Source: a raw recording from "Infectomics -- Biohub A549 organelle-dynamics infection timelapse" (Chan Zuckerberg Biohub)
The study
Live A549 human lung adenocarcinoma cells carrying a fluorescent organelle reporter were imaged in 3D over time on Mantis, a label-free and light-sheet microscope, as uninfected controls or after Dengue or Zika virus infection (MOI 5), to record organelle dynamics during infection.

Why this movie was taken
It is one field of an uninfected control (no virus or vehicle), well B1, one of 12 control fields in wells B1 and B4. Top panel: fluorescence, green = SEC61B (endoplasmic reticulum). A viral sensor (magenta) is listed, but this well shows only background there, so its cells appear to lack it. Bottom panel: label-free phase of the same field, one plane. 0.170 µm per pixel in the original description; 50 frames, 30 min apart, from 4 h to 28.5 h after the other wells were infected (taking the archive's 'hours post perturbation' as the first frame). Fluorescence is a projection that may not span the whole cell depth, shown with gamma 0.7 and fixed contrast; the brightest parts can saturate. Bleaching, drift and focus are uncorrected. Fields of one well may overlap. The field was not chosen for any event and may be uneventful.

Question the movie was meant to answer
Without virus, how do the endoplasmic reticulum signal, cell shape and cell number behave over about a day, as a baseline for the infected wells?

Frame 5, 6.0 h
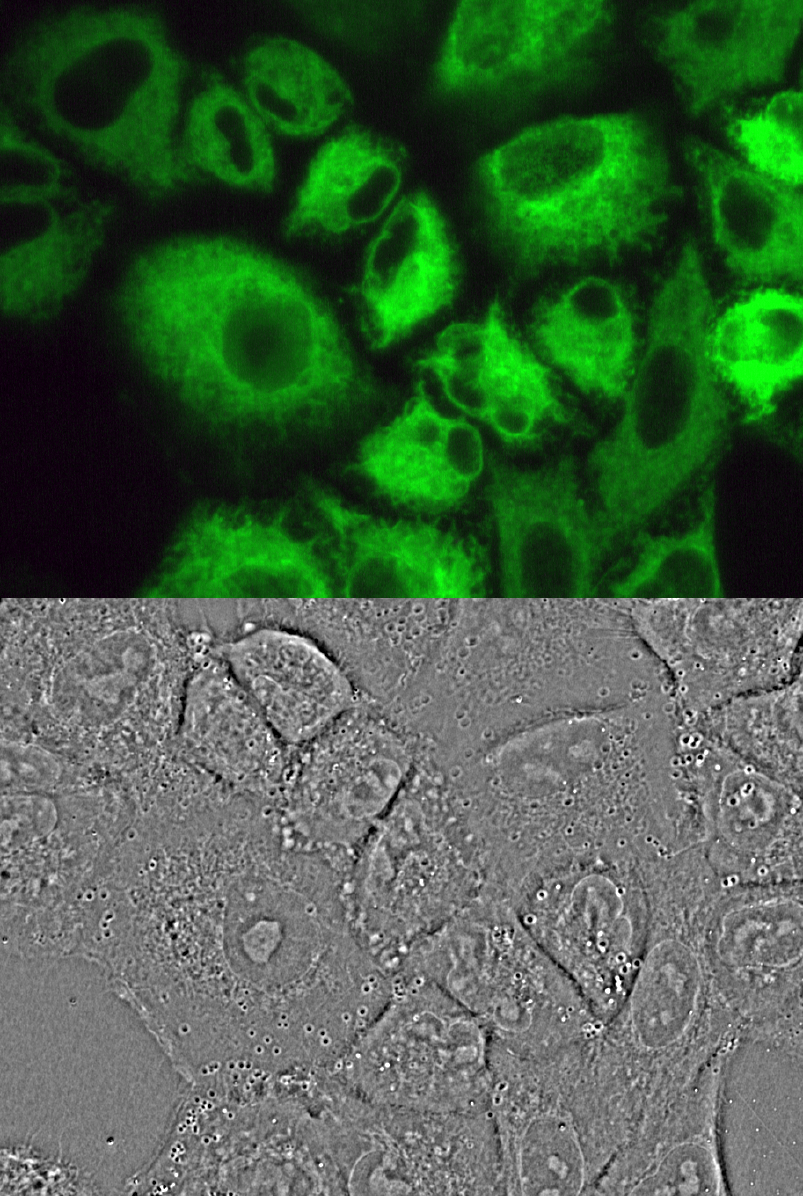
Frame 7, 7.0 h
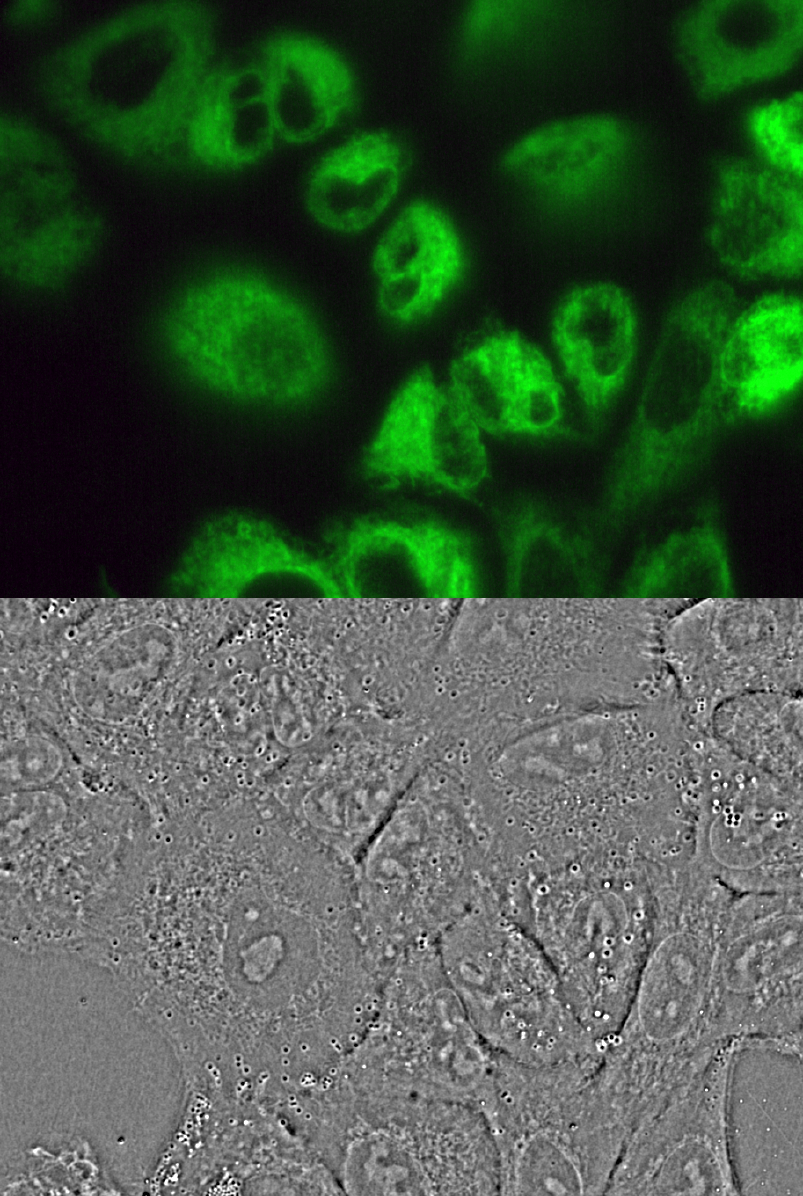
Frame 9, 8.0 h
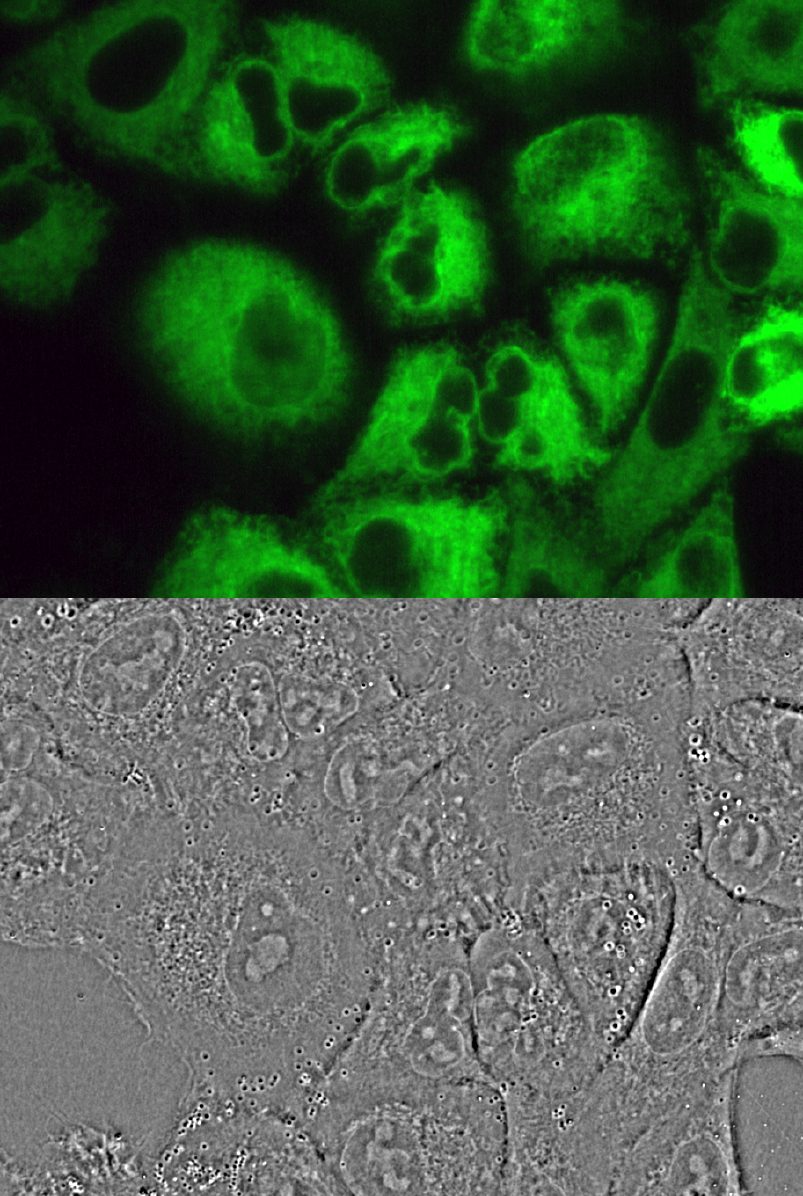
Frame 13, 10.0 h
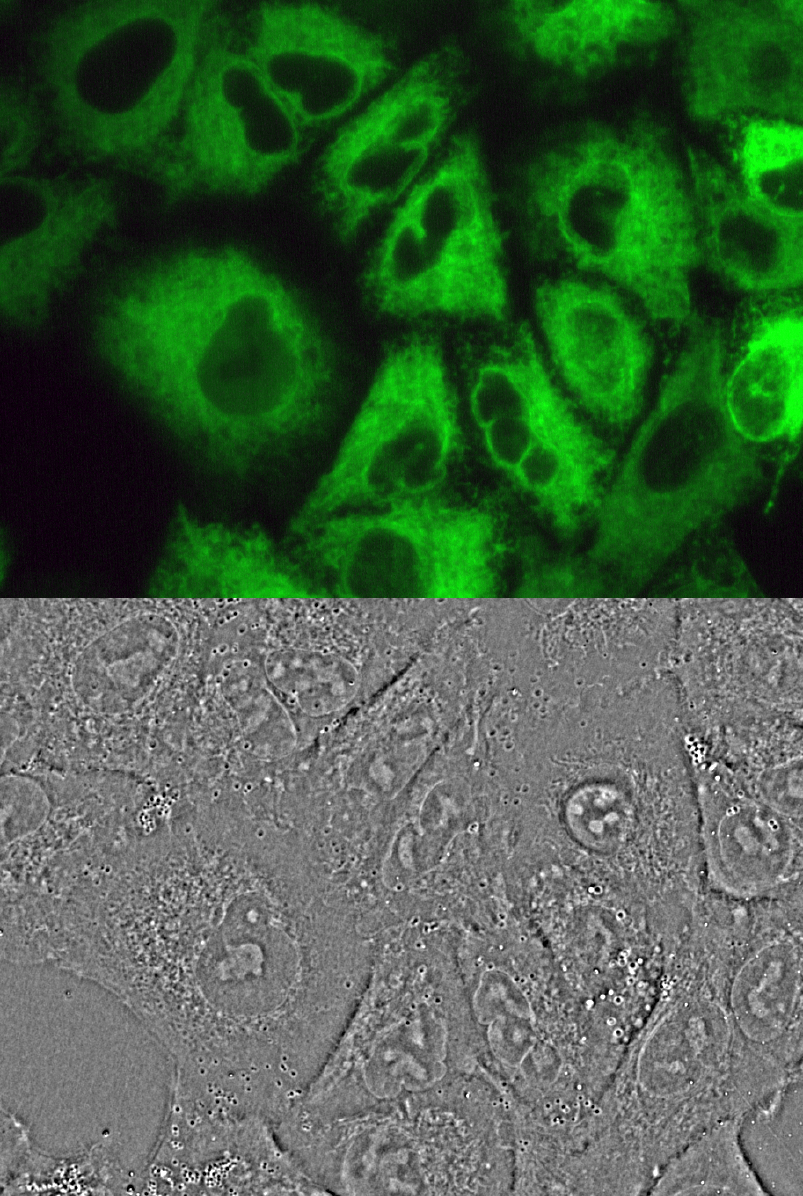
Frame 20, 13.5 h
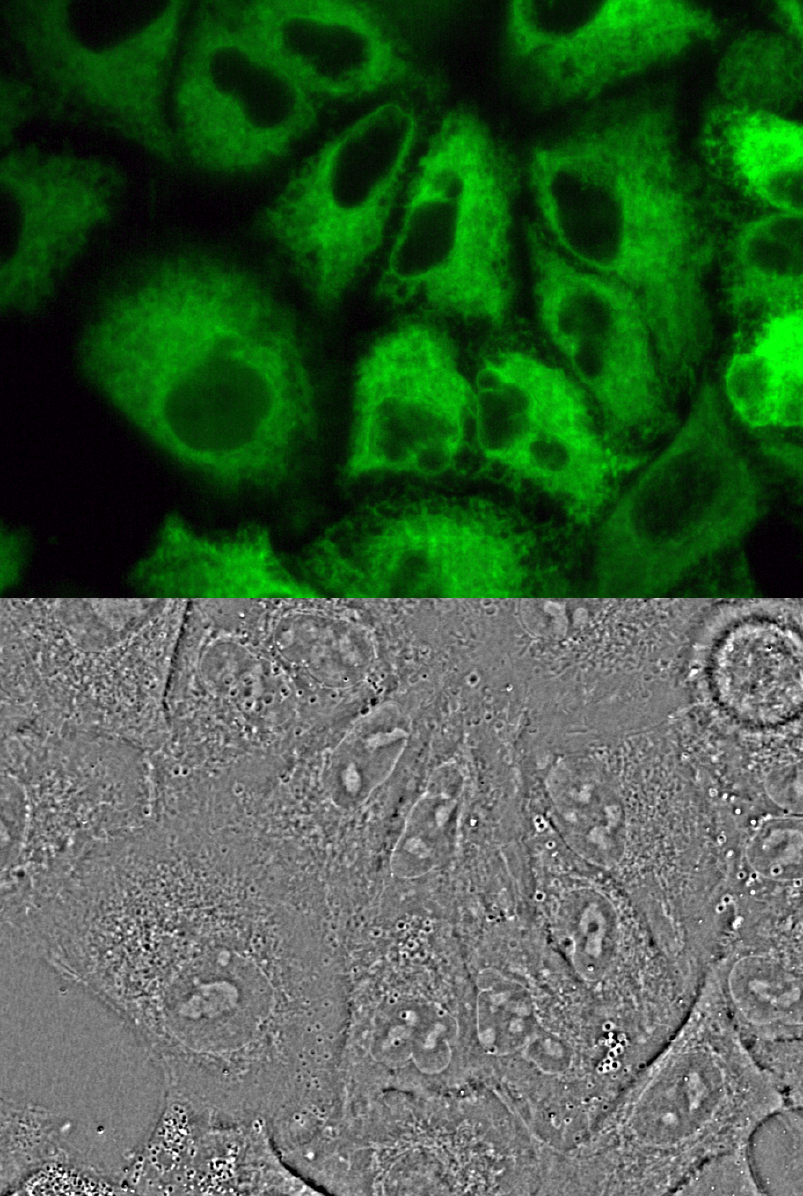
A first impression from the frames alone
Interphase nucleus rounds up, then re-elongates along a different axis. Seen: the nucleus is a long oval at 8.5 h. At 9.5-10.0 h it is small and sharply outlined, with compact bright nucleoli, and SEC61B membrane presses into one side. By 11.0 h it is a broad oval again, but its long axis is turned strongly from the original direction. The earlier notes record contraction and recovery but not the new axis. Known: cytoskeletal tension and spreading flatten nuclei, and osmotic change alters their volume. Inference: the cell briefly lost the forces that flatten its nucleus and re-polarised in a new direction, so this looks more like a mechanical reset than early death. The cell divided normally about 12 h later. Without 3D, rounding upward cannot be separated from true volume loss.

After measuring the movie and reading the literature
A nucleus shrinks, turns 80 degrees, then flattens
In one uninfected human lung cancer cell the nucleus drew in to about half its visible area for about an hour while the cell stayed spread, turned roughly a quarter turn together with its contents, flattened out again, and the cell divided about 12 hours later.

In this one uninfected A549 cell the nucleus does what the first reader described. Followed by its four nucleoli, it is one nucleus throughout. Its outline in the phase plane falls from 7310 px² at frame 9 to 3500 at frame 13 and is back to 7047 at frame 15. It goes from oval to round to oval, and its long axis moves from about 34 degrees to 105-122 degrees.

The tests that would settle the cause, nuclear height, volume and cytoskeletal markers, cannot be run on these files. Rounding upward, loss of flattening tension and re-polarisation stay inferences.

The reader's reading needs a correction. The contents turned with the outline: nucleoli rotated by 17, 45, 75 and 92 degrees at frames 12 to 15, and landmark-free registration gave 18, 42, 72 and 90. A neighbouring nucleus stayed within 6 degrees per step, net zero. So the final axis is mostly the old one turned, with some stretching.

Several measurements limit this. The halving of area is partly a single-plane effect: the dark SEC61B area fell only 18%, and its rim extends beyond the phase outline at frame 13. Projection or a changed section could thus have produced part of the shrinkage, though hardly the rotation of four nucleoli. In frames 1-7 the nucleoli turned 48-58 degrees the other way while the outline axis barely moved, so axis and contents are not always locked.

The cell stayed spread and had divided by frame 38, which argues against early death.

Compaction and recovery were seen in 2 of 5 other movies, both from one control well. The cell measured there compacted twice and rocked by up to 36 degrees, but ended with no net turn. Thus a lasting turn accompanied 1 of 3 measured compactions. The remaining three movies showed none in a coarse eye screen.

In-plane nuclear reorientation, with the actin cap governing height and turning, is published (PMC5974301), and reversible flattening is a standing model (PMC8730821). What is left is a clear single case. As a baseline caution, a small sharp nucleus in one frame need not be a sign of dying; this rests on two control cells followed through recovery.

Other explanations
1. Reshaping along a new axis with contents not turning: about 10%. Against: contents turn about as far as the outline over f10-17 by two methods. For: non-rigid deformation, and outline and contents came apart in f1-7.
2. Out-of-plane tilt, or the nucleus moving relative to the phase plane: about 14% as the main cause, likely a contributor to the area fall. For: channel outlines differ at f13 and the SEC61B-dark area fell only 18%. Against: four sharp nucleoli throughout, no mirror flip, and a neighbour that does not turn.
3. True volume loss (osmotic, pre-death): about 4%. Against: recovery in about 1 h and later division. Volume not measured.
4. Wrong nucleus, focus or frame artefact: about 1%. Against: continuous nucleoli, steady phase contrast.
5. Abortive mitotic entry: about 1%. Against: nucleoli and envelope persist.

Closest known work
Nearest: PMC5974301 (passages opened). Fibroblast nuclei turn in plane so the long axis follows the future migration axis; disrupting the perinuclear actin cap raises nuclear height and impairs reorientation. It cites dynein-driven nuclear rotation, which I did not open. Same: in-plane turn, and a link between turning and flattening. Differs: perturbed MEFs and U2OS cells. Left as new: only a time-resolved single case, in an unperturbed A549 cell, of transient compaction coinciding with a turn.

PMC8730821 (passages opened): nuclei flatten and round with moving cell boundaries at constant volume. Same: reversible flattening. Differs: rounding is tied to cell rounding; here the cell stays spread.

PMC6373915 (passages opened): tracks nuclear axis and Golgi position in motile fibroblasts. Same: axis reorientation. Differs: no compaction in the passages read.

PMC12910434 and PMC6726894 (abstracts only): nuclear flattening, not a transient reversal.

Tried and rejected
Direct landmark matching from f10 to f15 was ambiguous (a -88 degree assignment fits nearly as well), and for f12 to f14 a different assignment fitted better (4.6 against 5.4 px). The result rests on chained single-frame steps and registration. My earlier statement that turning was slow before the event is withdrawn for f1-5: it held only for f5-9. My earlier neighbour control covered f9-12 only; it now covers f9-17. Phase-granule direction was contaminated by the neighbouring cell and not used. SEC61B-dark area is not a reliable nuclear area, because ER overlies the nucleus and focus shifts. Micrometre sizes are not given because the panel may be resampled.

